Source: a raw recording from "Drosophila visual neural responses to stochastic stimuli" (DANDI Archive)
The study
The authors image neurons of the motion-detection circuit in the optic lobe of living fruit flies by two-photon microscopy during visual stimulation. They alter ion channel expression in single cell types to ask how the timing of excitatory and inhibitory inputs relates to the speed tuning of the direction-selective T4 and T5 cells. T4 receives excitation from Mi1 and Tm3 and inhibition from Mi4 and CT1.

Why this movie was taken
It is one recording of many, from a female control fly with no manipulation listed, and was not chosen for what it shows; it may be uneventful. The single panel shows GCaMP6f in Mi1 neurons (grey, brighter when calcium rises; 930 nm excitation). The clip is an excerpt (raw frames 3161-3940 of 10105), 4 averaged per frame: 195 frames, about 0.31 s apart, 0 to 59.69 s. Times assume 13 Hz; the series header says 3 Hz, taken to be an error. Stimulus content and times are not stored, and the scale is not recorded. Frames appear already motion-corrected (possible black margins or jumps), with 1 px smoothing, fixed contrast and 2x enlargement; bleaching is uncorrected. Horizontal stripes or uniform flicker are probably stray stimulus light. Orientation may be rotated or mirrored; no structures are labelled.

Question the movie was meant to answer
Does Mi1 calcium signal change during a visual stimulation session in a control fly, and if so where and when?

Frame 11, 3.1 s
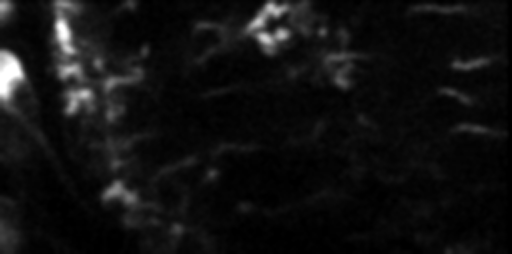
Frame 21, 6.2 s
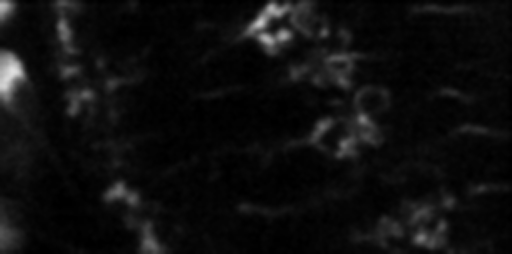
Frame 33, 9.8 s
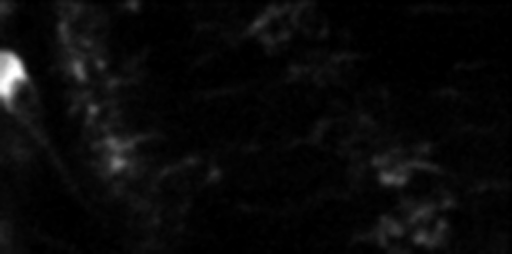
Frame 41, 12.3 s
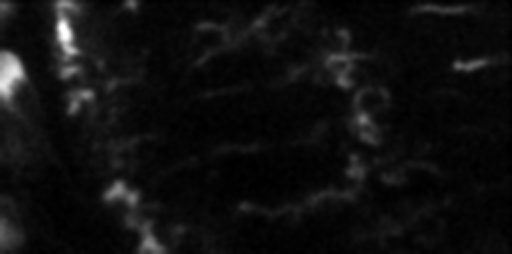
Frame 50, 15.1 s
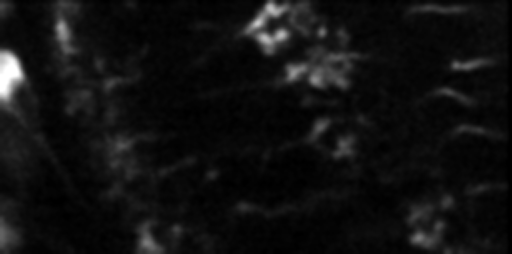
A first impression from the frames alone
Two tempos in one field: one group of Mi1 structures recurs about every 7 s, the row and axons about every 10 s or more. In the frames and notes, the cell body with its spot rises near 2.2, 9.5, 15, 22.5, 29.5, 35.4, 42.5, 50.8 and 56.6 s, with an extra rise near 17 s. The outer band's middle clumps light near 1.8, 10.2, 15.4, 21.5, 30.2, 36.3, 42.5, 51.1 and 57.8 s. The forked process follows a similar schedule, often about 1 s after the cell body. Row arbors and most axons light only five or six times in the same minute. The summary treats about 10 s as the general rhythm, but one common period cannot describe both groups. The faster group also tends to respond more briefly. Known: each Mi1 mainly follows light in its own column, so different local stimulus statistics are the simplest cause. Inference: the middle clumps may include the superficial arbor of the cell whose body is visible. A difference in intrinsic dynamics or in inhibition between cells is more speculative.

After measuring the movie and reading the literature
Fly visual cells pulse at unequal tempos
In one minute of one fly's recording, 5 of 23 measured parts of Mi1 visual neurons pulsed about every 6 to 8 seconds while most others pulsed about every 10, but 16 of the 23, fast and slow, also matched themselves about 20 seconds later, so the two tempos may be three and two pulses per turn of one shared, probably visual, cycle.

The decisive test, aligning each structure to the stimulus and its receptive field, cannot be run: the stimulus is not stored. What follows describes 23 hand-placed structures in one plane of one fly over one minute; several belong to the same cell.

Mi1 neurons occur once per column of the fly medulla and are expected to brighten when their own point in space brightens. The first reader saw two tempos. The event times are right: 9 events for the cell body, 10 for its spot, 9 for the fork and 8 for the middle clumps, against 4 to 7 in the deeper row, end cluster and axons. Five of 23 structures correlate with themselves at 6.8 s and 16 of 23 at 10.2 s. A single common interval process gives too little spread, and the ranking holds in both halves of the clip (rho 0.62). Longer periods go with longer pulses (rho 0.82).

The claim must be narrowed. Counts do not split into two classes (BIC 97.7 for one, 103.4 for two). Only 7 of 23 structures exclude 10.2 s. The cell body and spot are one cell, so the reader's fast set is about three units. The middle clumps are irregular and match that cell poorly.

A further measurement changes the reading. Sixteen of 23 structures, including cell body, spot, middle clumps and fork, also repeat near 20.3 s. Three fast pulses or two slow ones fill the same 20 s. A 10 s band exceeds a matched noise null in 6 of 6 movies, and a peak near 20 s appears in 5 of 6. The simplest cause, inferred, is a cyclic visual stimulus seen differently by each column (about 65%).

Some measurements oppose this. Seven of 23 structures do not repeat at 20.3 s, and four of them (end2, rowE, ax2, horiz) are anti-correlated there. Neighbouring row arbors do not replay one sequence at a delay. Seventeen of 23 are more regular than a moderately variable null. An intrinsic column rhythm is therefore not excluded (about 20%). The 20 s reading is post hoc and spans fewer than three turns.

Averaging four frames cannot easily create different periods in different structures, but raw frames were not available. A single plane can mix cells, which may explain the middle clumps.

The source paper could not be opened. The nearest paper opened, PMC13211874, already shows plateau-shaped Mi1 responses to light; what is left is the column-to-column difference in recurrence, probably an ordinary consequence of the stimulus.

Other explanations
1. Self-sustained slow rhythm or bistability of single Mi1 columns or their local loops, perhaps an abnormal state, about 20%. For: 17 of 23 structures are more regular than a CV-0.5 gamma null, 22 of 23 spend only 5-16% of samples at mid-level, end2, rowE, ax2 and horiz anti-correlate at 20.3 s, dF/F 4.6 vs 1.1-2.5 elsewhere. Against: the shared 20.3 s repeat in 16 of 23, the 10 s band in 6 of 6 movies, only 7 of 23 excluding 10.2 s. High vector strengths at fitted periods are weak evidence with 4-10 events. Needs darkness or uniform grey: not available.
2. Mixed structures within an ROI or single plane, about 12%: overlap adds events and may explain the irregular middle clumps (CV 0.30) and cl3 (0.32); not fork (0.12) or cell body (0.15).
3. Movement, focus, bleaching, averaging, about 3%: pulses are asynchronous (median pair r 0.13) and shifts small. Averaging four frames could alias a fast flicker, but would tend to give all structures one period; untested without raw frames.
4. Middle clumps belong to the visible cell: weak. midB vs cell body r 0.49, vs spot 0.33, against cell body-loop 0.79; midB misses the 35.7 s event.
5. Differences from other movies due to noise: partly. Noise matched to other5 raises CV here from 0.14 to 0.34, vs 0.63 there.

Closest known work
Nearest: PMC13211874 (opened, matched passages). Mi1 GCaMP6f gives a transient then a sustained plateau to an ON flash, and C2 shapes its size and duration. Same: cell type, indicator, plateau pulses. Left as new here: different recurrence intervals among structures of one field, with a shared 20 s repeat in 16 of 23; no new mechanism is shown.
PMC8891015 (opened): Mi1 voltage correlates positively with luminance in its receptive field, which supports the local-light account.
PMC10882054 (opened): temporal variability within a columnar type, but in Tm9, OFF pathway, no rhythms.
PMC7485980 (opened): 0.04 Hz (25 s) oscillations from brain movement in optic-lobe imaging; slower, and here pulses are asynchronous.
PMC6823504 (opened): Mi1 voltage and glutamate imaging at about 13 Hz with stochastic stimuli; method neighbour.

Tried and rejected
Two discrete classes: BIC prefers one. One common renewal process: rejected. Threshold dependence: rejected. Private, precise periods for many columns, which my first draft stressed: narrowed, since only 7 of 23 exclude 10.2 s and 16 of 23 share a 20.3 s repeat. 'Clean regular pulses in 0 of 5 other movies', also from that draft: withdrawn, because other2 is regular in a check. Single drifting pattern: not supported. Motion and duplicates: rejected. Same structures in the same fly's other movie: impossible, other plane. Small-cluster segmentation gave noise-driven crossings, so larger clusters were used. Ten searches found no report of column-specific Mi1 rhythms.

